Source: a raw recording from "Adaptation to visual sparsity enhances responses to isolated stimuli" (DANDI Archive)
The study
The authors image genetically targeted optic-lobe neurons in living, head-fixed flies viewing light and dark patterns, and ask whether responses depend on stimulus sparsity, that is, whether contrast changes are rare and isolated or dense. The optic lobe has repeating columns serving neighbouring points in visual space, and ON (brightening) and OFF (darkening) pathways.

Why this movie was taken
It is one of many recordings collected to compare cell types and stimuli; it was not chosen for what it shows. Mi1 neurons (ON-pathway medulla cells) of a female, 2-7 days old (GACh3.0/+; R19F01/+), express GRAB-ACh3.0, brighter with more extracellular acetylcholine. Top: fluorescence. Bottom: change from each pixel's clip median (grey none, white brighter, black dimmer). One two-photon plane; first minute of 15; 5 raw frames averaged, about 0.38 s per frame at the stated 13 frames/s (the file also carries a conflicting rate of 3). Background subtracted, smoothed; scale unknown. Stimulus identity and times are not recorded. Large alignment jumps were undone in 186 raw frames; remaining whole-image jumps and paired black and white edges may be motion, speckle is photon noise, and faint stripes may be stray light.

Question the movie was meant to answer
Does the acetylcholine signal at Mi1 cells change during visual stimulation, and if so where and when?

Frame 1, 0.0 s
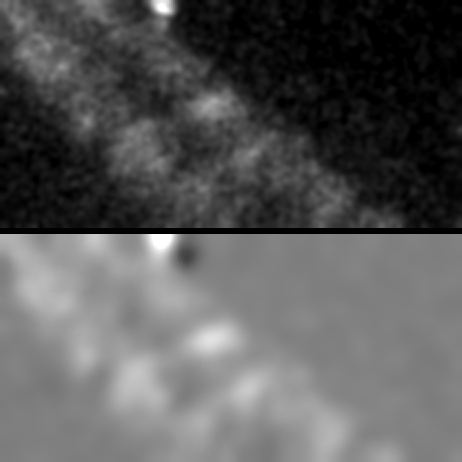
Mi1 neurons repeat once per column across the fly's medulla, and each sends arbors into several layers. In other work, brightening excites Mi1 because the signal from L1 is sign-inverted; this needs a glutamate-gated chloride channel, with GABAergic inhibition contributing [PMC6845231]. Mi1 then probably releases acetylcholine onto the T4 motion detectors. Here the Mi1 membrane carries GRAB-ACh3.0, a muscarinic-receptor-based sensor that brightens when acetylcholine binds outside the cell. The transmitter could come from Mi1 itself or from cholinergic neighbours such as L3, L5 and Tm3, so the sensor reports the local supply at Mi1, not Mi1 voltage. The experiment asks whether light and dark patterns change that supply, and in which columns and layers.

Two roughly parallel, patchy bands of sensor-bearing membrane are visible, separated by a dimmer zone. They are probably Mi1 arbors in two medulla layers, with the patches perhaps being neighbouring columns, though layer identity is not given. Many patches in both bands sit above their clip median, most strongly one in the band bordering the empty region. Acetylcholine may therefore be high at the start, but early sensor bleaching would also look like this. The brightest spot is paired with a dark one, pointing to tissue displacement there, so no visual response can be assigned yet.

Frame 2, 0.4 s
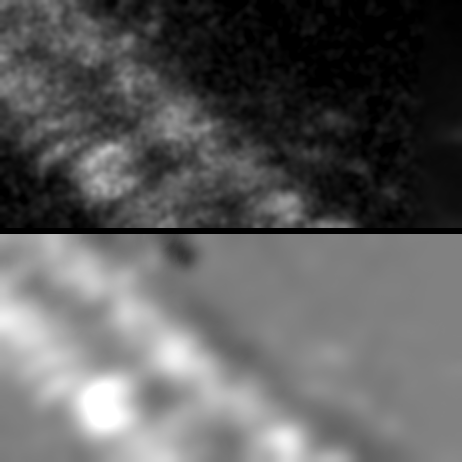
The medulla moves under the microscope, but the Mi1 arbors also brighten, so displacement is not the whole change. Both bands slide together by roughly one patch width, and the strongest patches keep their order along each band. The dark rim along the outer band marks where arbors usually lie but are now missing. The fly's brain probably shifted with muscle activity or breathing, though imperfect alignment could contribute, as the blank strip at one side suggests. When the shift is allowed for, the bands are about a fifth brighter than at 0.0 s.

One inner-band patch stands out most, with thin oblique streaks beside it. The intense spot at the outer band's edge is gone, while the dark mark at its usual site remains. The plane has therefore probably shifted in depth as well, cutting through different parts of the arbors, and that could supply some or all of the rise. Acetylcholine may be high in these first moments, as it could be if the arbors are responding to the start of illumination, but nothing here separates that from a richer plane or from unbleached sensor.

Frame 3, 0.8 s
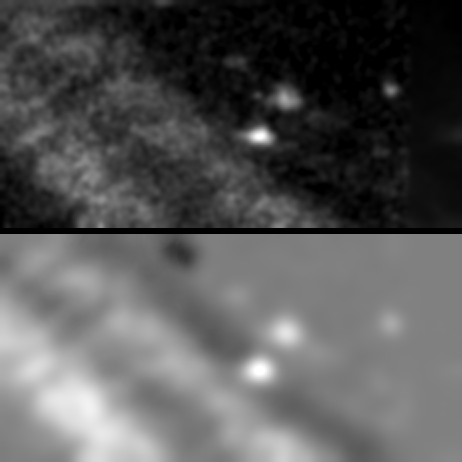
The Mi1 arbors fade by about a fifth while the medulla is still shifting and the imaging plane probably cuts a different depth of tissue. Both bands have slid farther from the empty region, leaving a broader dark rim at the outer band's usual edge, and their patches have become fainter and less distinct together. Movement in depth could account for the fade here. However, four other flies recorded the same way also start bright and fade over about the first three seconds, two of them with very little movement. Part of this decline is therefore probably sensor bleaching or a falling acetylcholine signal after the recording begins.

Compact bright spots appear outside the outer band, where almost no sensor was visible 0.4 s ago. They are smaller than the arbor patches and have no dark partner beside them, so they have probably entered from another depth. They could be Mi1 neurites cut across, or autofluorescent material; the frames can't tell, and one may be the displaced structure whose usual site stays dark. The inner-band patch that stood out earlier has become broader and dimmer as the tissue moved.

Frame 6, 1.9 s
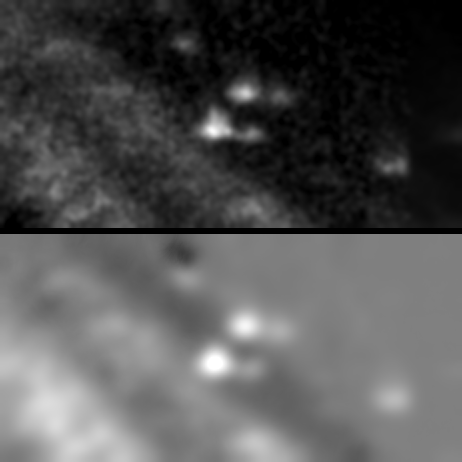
The medulla lurches again, so this interval reports brain movement rather than acetylcholine release. Its position wavers until 1.5 s, smearing the compact spots outside the outer band sideways, and then most of the displacement comes within one averaged frame. The two brightest spots move together and keep their spacing, and a distinct outer-band patch shifts the same way, though apparently less far. The spots are therefore probably fixed in the tissue, which fits Mi1 neurites running to the medulla from their cell bodies but doesn't rule out autofluorescence. Each spot's faint companion has the same offset, so it is probably the same structure averaged before and after the jump, not a second neurite.

Much of the Mi1 arbor looks fainter, while the isolated spot farther out is lost and another appears deeper along the tissue margin. A depth shift probably contributes. A modest acetylcholine fall can't be excluded, but nothing here isolates one to a column or layer.

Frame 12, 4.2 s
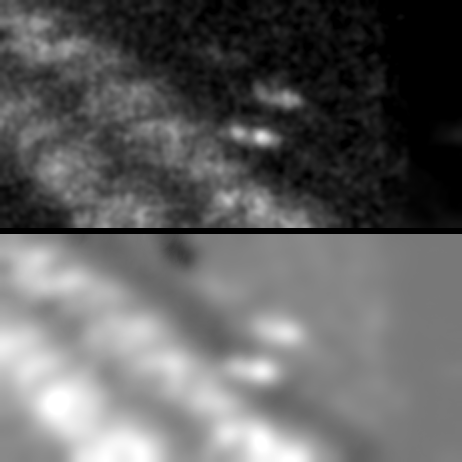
The Mi1 arbors brighten strongly in both medulla bands at the end of this interval, probably because a sudden brightening of the fly's view releases acetylcholine onto them. Until 3.8 s the arbors stay faint. By 4.2 s, within one averaged frame, they are about 70% brighter, and patches in both bands become distinct. The slight haze and extra noise over the tissue-poor region appear at the same time, as stray light from the visual display would cause. That haze is only a small fraction of the arbor rise, so it cannot supply the rise itself.

The tissue jumps too: the two compact spots outside the outer band, sharp and slowly drifting from 3.1 to 3.8 s, dim and stretch into doublets as if averaged across a jump. In this recording alone a depth shift through denser arbor could therefore explain the rise. But four other flies recorded the same way show their arbors brightening at this same moment, two of them with almost no movement, and their background noise rises with it. A shared stimulus is much likelier than a shared lurch. The release could be Mi1's own or that of other cholinergic columnar cells, and its size here may be inflated by movement.

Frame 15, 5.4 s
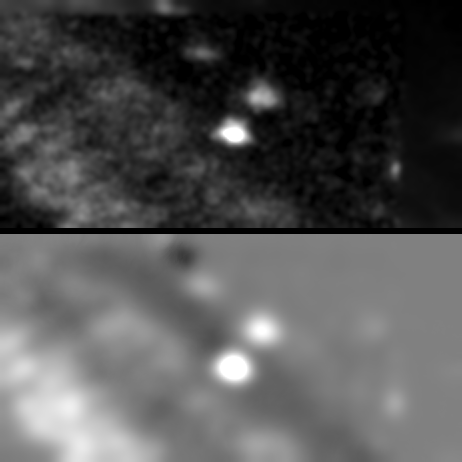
The Mi1 arbors' brightening fades over about a second, as expected if acetylcholine release is strongest at the onset of light and then declines. Much of the extra signal is lost by 4.6 s and most by 5.0 s, and the haze over the tissue-poor region is gone by 5.4 s. In other work, Mi1 calcium likewise rises transiently at a light step and decays toward a plateau within 2 s [PMC6845231]. Four other flies show their arbors fading over the same second, including two that barely move.

Movement still shapes the pattern in this fly. The outer band loses most of its patchiness, while the inner band stays above its median, and a tilted plane leaving the outer arbors is the likeliest reason. The compact spots support that reading: their doublets widen at 4.6 s, smear into streaks at 5.0 s, then collapse into two compact, intense spots by 5.4 s while the arbors are dim. Less motion within the average explains some of that gain. Other small spots also appear farther along and beyond the medulla's margin, so the plane has probably changed depth again. The difference between the bands therefore cannot be read as layer-specific release.

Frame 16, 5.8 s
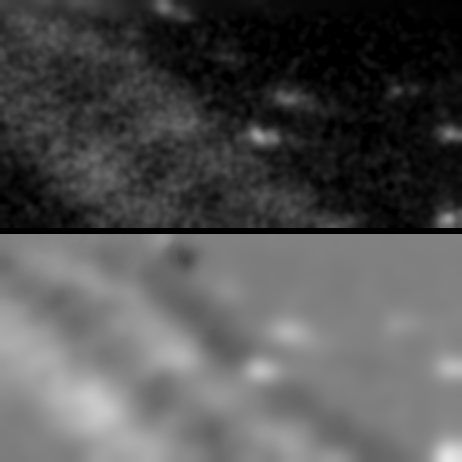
The medulla shifts sideways again, nearly as one piece, so most of this change is still movement rather than acetylcholine release. The two compact spots, two fainter structures beyond the outer band and the brightest inner-band patch all move in the same direction by about the same distance. This rigid shift strengthens the view that the spots are fixed in the tissue.

The spots also dim sharply and stretch into short doublets, probably from motion within the average plus a depth change. Two others now visible far outside the outer band may only have entered the imaged area, since that strip was mostly blank at 5.4 s.

The Mi1 arbors change unevenly. Inner-band patches lose much of their excess over the median, while the outer band becomes modestly brighter and more continuous. This reversal weakens the idea of an outer-layer acetylcholine fall and fits a tilted plane cutting more outer arbor again. Opposite transmitter changes in the two layers remain possible, but nothing here isolates them.

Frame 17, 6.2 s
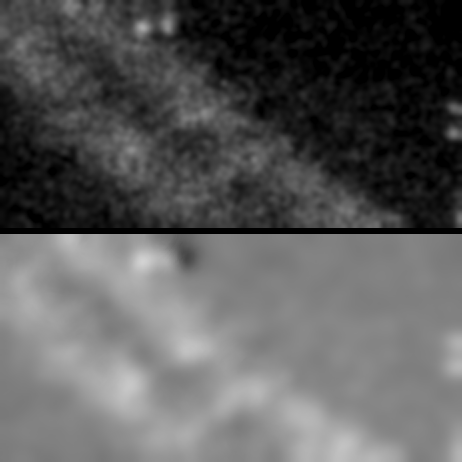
The Mi1 arbors brighten again, two seconds after the last pulse, probably because a second brightening of the visual display releases acetylcholine onto them. Both bands now exceed their median along much of their length, about 30% brighter overall than at 5.8 s, with little dark flanking. The four other flies recorded the same way brighten at or just after this moment, and light noise rises again over their tissue-poor regions. Repetition on a shared schedule is hard to explain by one fly's brain movements.

The medulla also swings back toward its usual place and probably its usual depth. Both bands shift toward the tissue-poor region and become sharper and patchier, while the dark rim fills in as arbor reoccupies it. The two compact spots outside the outer band vanish, as if the plane has left their depth. A bright pair now lies at the outer band's edge, beside the still-dark mark. It may be the structure missing from that site, not yet fully back, but its identity is uncertain. Return to denser arbor and less bleaching probably add to the rise, so its size in either layer is not a clean measure of transmitter.

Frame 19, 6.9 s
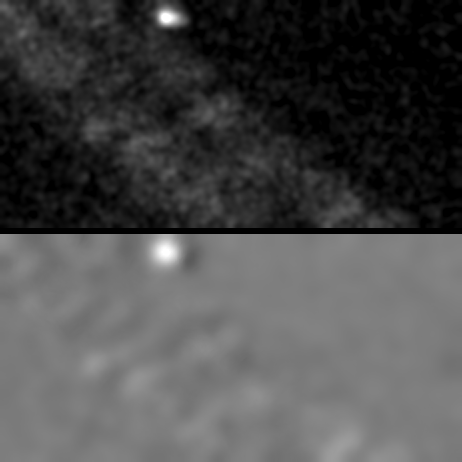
The Mi1 arbors in both medulla bands dim together and end near their clip median, completing a second brief pulse like the one that began at 4.2 s. Acetylcholine is probably falling back after a transient release at light onset: most of the extra signal has gone by 6.5 s, and the faint light over the tissue-poor region drops a little later. The other flies recorded the same way fade after this pulse as well, including those that hardly move.

The pair at the outer band's edge meanwhile becomes one intense spot, probably a single structure that had been averaged across a jump. It now lies close to its shrinking dark mark, supporting its identity as the missing structure. Its brightness above the median suggests that the plane cuts it unusually squarely, though less motion blur would also help.

From 6.5 to 6.9 s the spot and the main patches move little while the arbors fade further, which also argues against sideways movement as the cause. Depth drift may add to the fall, and no column or layer stands out as responding alone.

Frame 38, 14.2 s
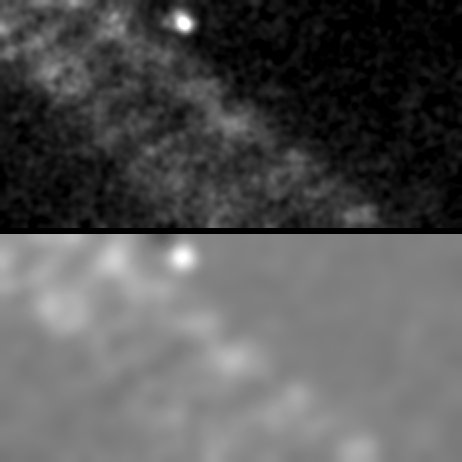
The Mi1 arbors pulse every two seconds, brightening at 8.1, 10.0 to 10.4, 12.3 and 14.2 s, and this rhythm is almost certainly a response to a repeating visual stimulus. Each pulse lifts both bands by roughly half and is nearly gone within a second. Small increases in background noise accompany the pulses, as stray light from flashes would cause. Four other flies recorded the same way pulse at nearly the same moments, two of them almost motionless, so brain movement cannot be the common cause. The likeliest event is acetylcholine release across many columns at each full-field brightening, followed by adaptation and clearance.

The compact structure at the outer band's edge serves as a landmark and shows that position is not the driver. It jumps between two sites, but the pulse peaks at 8.1 and 10.4 s occur at one and those at 12.3 and 14.2 s at the other, and the arbors are dim at both sites between pulses.

The outer band rises proportionally more than the inner band in these pulses. That could mean more acetylcholine reaching one layer, or simply a different share of responding membrane there. Whether Mi1 or a cholinergic neighbour supplies the transmitter is not shown.

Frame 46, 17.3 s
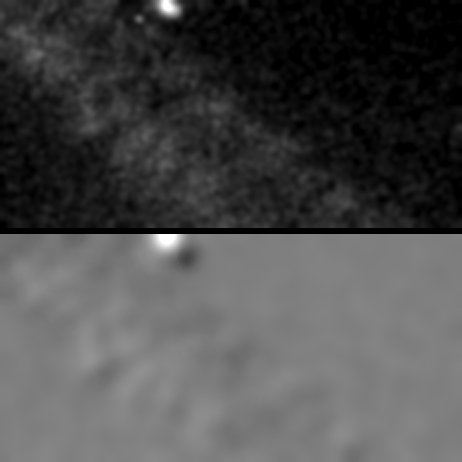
The Mi1 arbors give one more pulse in the two-second series, brightening at 16.2 s in nearly the same pattern as at 14.2 s. The same columns are therefore probably receiving acetylcholine again at each brightening of the display. Patches in both bands stand out at 14.2 s, are much fainter by 14.6 s, and reappear at matching sites at 16.2 s before fading again by 16.9 s. The outer-edge landmark is at almost the same place at both peaks and through the first fade, so sideways motion explains neither; its streak at 15.4 s and later shift do show motion between them.

Each fade is mostly complete within about 0.4 s at the stated frame rate. Depth movement is not needed to explain this, because nearly motionless flies recorded the same way show pulses at these times that also fade within about a second. Extracellular acetylcholine and the bound sensor must therefore both fall on this timescale in the medulla, with cholinesterase clearance probably contributing.

By 17.3 s the arbors are back near their median, and the landmark's dark flank and the weak arbor stripes mainly report displacement.

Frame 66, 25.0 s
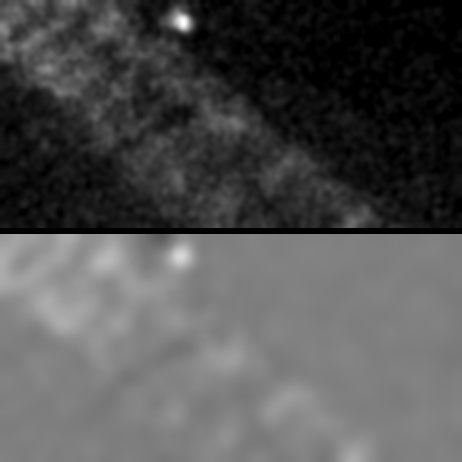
The two-second pulses stop, and the Mi1 arbors at the landmark's end of the medulla hold a sustained excess instead. No further pulse of the earlier kind follows 16.2 s, so the repeating stimulus has probably ended or changed. From about 18.5 s both bands near the landmark lie well above their level between pulses, and by 25.0 s they have climbed somewhat further, while the arbors farther along stay close to theirs. A smooth, regional rise lasting seconds fits acetylcholine supplied to one part of the columnar map, as a slow or stationary pattern in that part of the visual field could evoke. One other fly recorded the same way shows a similar sustained regional excess at this time, but the match is looser than for the pulses.

Movement is superimposed on this. The landmark slides along the medulla at 18.1 to 18.5 s, hops between sites, and splits at 21.9 to 22.3 s, when the arbors are smoothed by blur but only slightly dimmer. A tilted plane favouring arbors at this end remains possible.

The oblique stripes crossing the layers at this end are probably columnar Mi1 processes, accentuated by displacement. With stimulus times missing, this sustained excess is a weaker candidate for a response than the rhythmic pulses.

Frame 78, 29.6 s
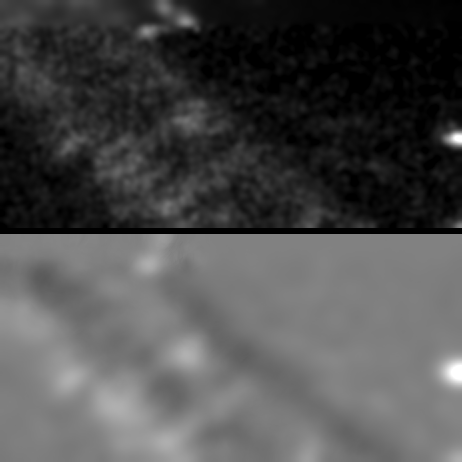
A wave of brightening travels along the Mi1 columns in both layers, from the landmark's end to the far end in about 1.2 s, which is what a bright edge or bar crossing the visual field would produce. The arbors beside the landmark peak at 26.5 s, those midway at 27.3 s, and those at the far end at 27.7 s, each nearly doubling. The wave is fading by 28.1 s, when an oblique stripe that is probably columnar Mi1 processes still stands out. Medulla columns map neighbouring points in space, so acetylcholine is probably being released in successive columns as the stimulus passes them.

The landmark moves little from 25.0 to 26.5 s, shifts along the medulla at 26.9 to 27.3 s, and is back by 27.7 s, so position does not follow the wave. A rocking plane is also unlikely, because other flies recorded the same way, including two that hardly move, brighten between about 27 and 28.5 s, and one shows the same order along its bands.

By 28.8 s most arbors have faded and the landmark is splitting. At 29.6 s both bands have slid away from the tissue-poor region, leaving a dark rim with displaced patches beside it. Compact spots appear far outside the outer band, resembling the far pair at 5.8 s, so this is movement and not transmitter release.

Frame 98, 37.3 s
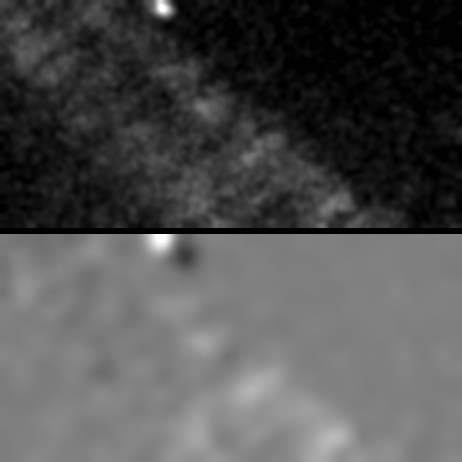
The Mi1 arbors brighten at the far end of the medulla from the landmark at the end of this interval, probably because acetylcholine is being released there as a stimulus enters that part of the visual field. By 30.8 s the tissue has returned from its lurch and the compact spots outside the outer band are gone. From 32.3 to 37.3 s the landmark mostly holds one of its sites, apart from brief hops near 33.8 and 35.4 s. The arbors stay near or slightly below their median and are faint at 36.2 s, with no pulses, as if the columns in view received little changing input.

The rise begins at 36.9 s, and by 37.3 s several outer-band patches stand out, with a weaker rise in the inner band. They have little dark flanking, and the landmark is at nearly the same place before and during the rise, so sideways displacement explains little of it. Other flies recorded the same way, two of them almost still, brighten in parts of their arbors around this time, which makes a tilt in this one fly an unlikely cause. Which transmitter-releasing cell is responsible remains unknown.

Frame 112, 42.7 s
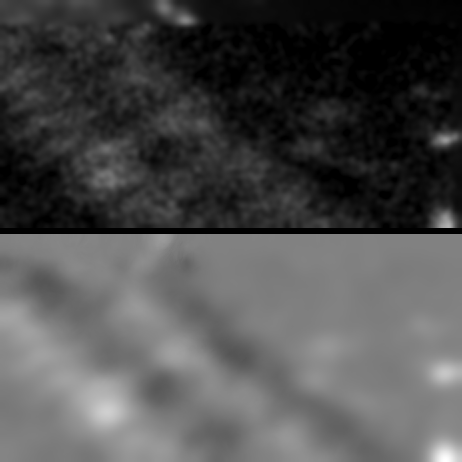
The brightening of the Mi1 arbors sweeps back along the medulla, from the far end to the landmark's end, so successive columns probably receive acetylcholine as a stimulus crosses the field in the opposite direction. Far-end arbors in both bands peak at 37.7 s, about double their resting level, and fade by 38.5 s. The middle and then the landmark's end follow, with bright inner-band patches and oblique stripes near the landmark at 38.8 s. The whole passage takes about 1.1 s, much like the earlier sweep the other way. Most of it has gone by 39.2 s, apart from a lingering inner-band excess near the landmark until about 40.0 s.

The landmark hops between its two common sites at 38.5 s, when the middle is already rising, so that displacement may alter the pattern but cannot set the order. Other flies recorded the same way brighten around 37.3 to 39.2 s, and one shows the same reversed order along its bands.

From 40.8 to 41.9 s the arbors are near their median. By 42.7 s both bands have lurched away from the tissue-poor region, leaving dark rims, and compact spots have reappeared outside the medulla. The bright inner-band patch resembles the one in earlier lurches, favouring re-exposed arbor. The landmark's doublet lies in a smooth margin, probably filled during alignment, so it can't show that the tissue stayed put.

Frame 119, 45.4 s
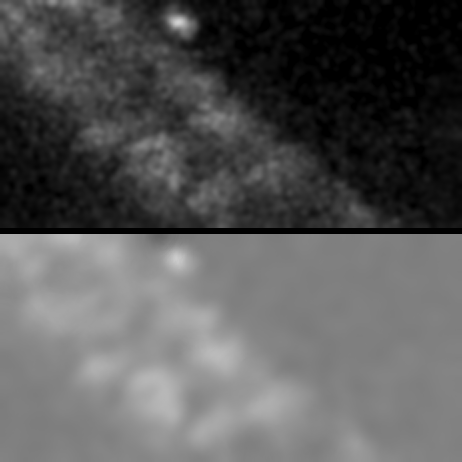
The Mi1 arbors brighten together along both medulla bands at 45.4 s, about double their level at 44.6 s, probably through another stimulus-evoked release of acetylcholine. Until 43.5 s the bands stay displaced. The bright inner-band patch fades almost in place while structures beyond the outer band sharpen, so depth drift is more likely than a local fall in transmitter. At 43.8 s the landmark re-enters beside its dark mark while its doublet still sits in the margin, which supports that doublet being an alignment artefact.

At 44.6 s the landmark is intense, yet the arbors lie slightly below their median. Nearly all the brightening comes between 45.0 and 45.4 s and has little dark flanking. The landmark shifts at this time, so a return to denser arbor may contribute. But the four other flies recorded the same way also brighten within about two seconds of this moment, one of them at 45.4 s, which favours a shared stimulus. The near-simultaneous rise along the band differs from the two earlier sweeps; an edge moving across the imaged row of columns instead of along it would do this, though that is a guess.

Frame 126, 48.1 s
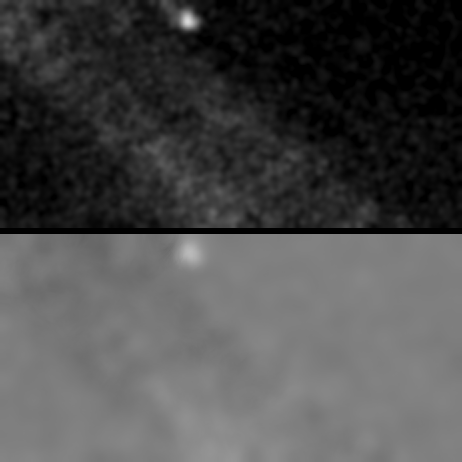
The Mi1 arbors' broad brightening fades within about a second, as the earlier stimulus-linked pulses did, so acetylcholine is probably falling after a transient release. Most of the outer band's excess is lost by 45.8 s. A large inner-band patch, away from the tissue-poor region, stays bright to 46.2 s but is gone by 46.9 s. The landmark stays compact, bright and almost still from 45.8 to 46.9 s, so sideways motion, blur or lost light explains this later fade poorly. A fast fade does not count against transmitter, since the earlier pulses faded as quickly.

Arbors at the far end brighten again weakly between 46.5 and 47.3 s, including an oblique stripe between the bands that is probably columnar Mi1 processes. This may be the tail of the response reaching those columns, and other flies also show peaks between 46.2 and 47.3 s. However, the landmark jumps to the medulla's other common position at 47.3 s, so changing arbor in the plane could produce or exaggerate the stripe. By 48.1 s the landmark is back and the arbors are near or below their median.

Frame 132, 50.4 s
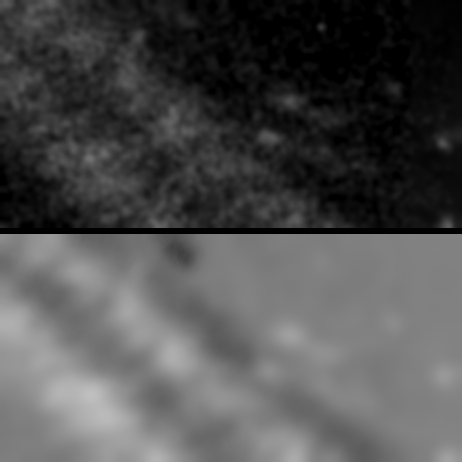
The Mi1 arbors stay quiet, then lurch with the medulla, so the bright end to this interval can't be read as acetylcholine release. At 48.5 s the landmark jumps toward its other common position and by 48.8 s it is back, yet the arbors remain near or slightly below their median throughout. This excursion alone therefore produces no pulse, which supports separating the earlier brightenings from the landmark's hops. The quiet lasts to 49.6 s while the landmark holds almost still.

By 50.0 s both bands begin sliding away from the tissue-poor region, and by 50.4 s dark stripes mark the sites they left. Compact spots reappear outside the outer band, while the landmark is lost, leaving a dark mark. The displaced patches are also brighter in the fluorescence itself, which sideways movement alone doesn't explain. Denser arbor entering the plane is likeliest, because the other flies recorded the same way show no matching shared brightening at this time.

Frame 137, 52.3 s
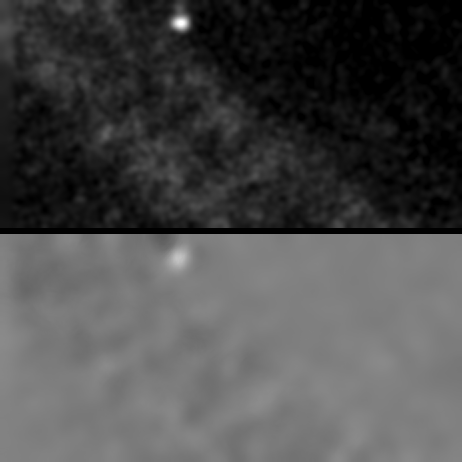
The medulla completes its lurch and returns, and the Mi1 arbors' excess ends with it, so this brightening again tracks tissue position rather than sustained acetylcholine release. At 50.8 s the arbors in both displaced bands are brighter and more distinct, and the compact structures outside the outer band brighten with them. By 51.2 s both have dimmed with the bands still displaced. Structures lying outside the arbor layers would not be expected to follow synaptic acetylcholine so closely, so a depth change through both is likelier, though motion also stretches the compact structures into doublets.

By 51.9 s the bands are sliding back and those structures have gone. At 52.3 s the landmark is intense and compact beside its dark mark, while the arbors lie near or slightly below their median. The same pairing followed the previous lurch, which strengthens the movement explanation. A brief release near 50.8 s can't be excluded, but no response outlasts the displacement.

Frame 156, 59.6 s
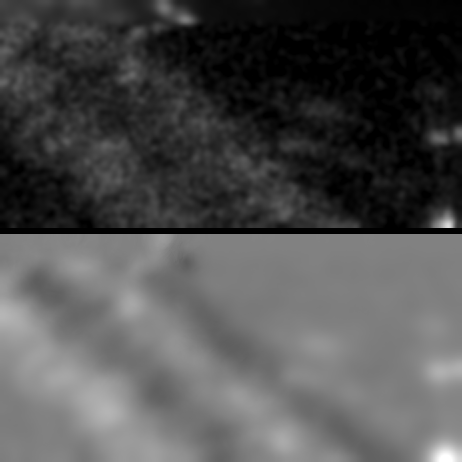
The Mi1 arbors brighten at the far end of the medulla and then at the landmark's end, probably as acetylcholine is released in two sets of columns by separate parts of the stimulus. At 54.2 to 54.6 s, excess spans both bands and the zone between them, mainly away from the landmark, and it has gone by 55.4 s. At 56.5 s both bands brighten strongly near the landmark, by about 110%, and by 56.9 s the excess is strongest midway along. A weaker inner-band remainder at 57.3 s fades by 57.7 s.

The landmark's position does not explain these rises: the far end stays bright as it hops between sites at 54.2 and 54.6 s, and it holds its 56.5 s position to 56.9 s while the excess moves along. The landmark end rises just after a hop, and blank margins at 56.5 s show a large alignment jump, so movement may add to that step. But other flies recorded the same way, two of them almost still, also brighten between about 55 and 57 s, and one shows the same two-part order, which favours a shared stimulus.

By 59.6 s both bands are displaced, leaving dark stripes, and compact spots reappear outside the outer band, as in earlier lurches. That last change is movement.

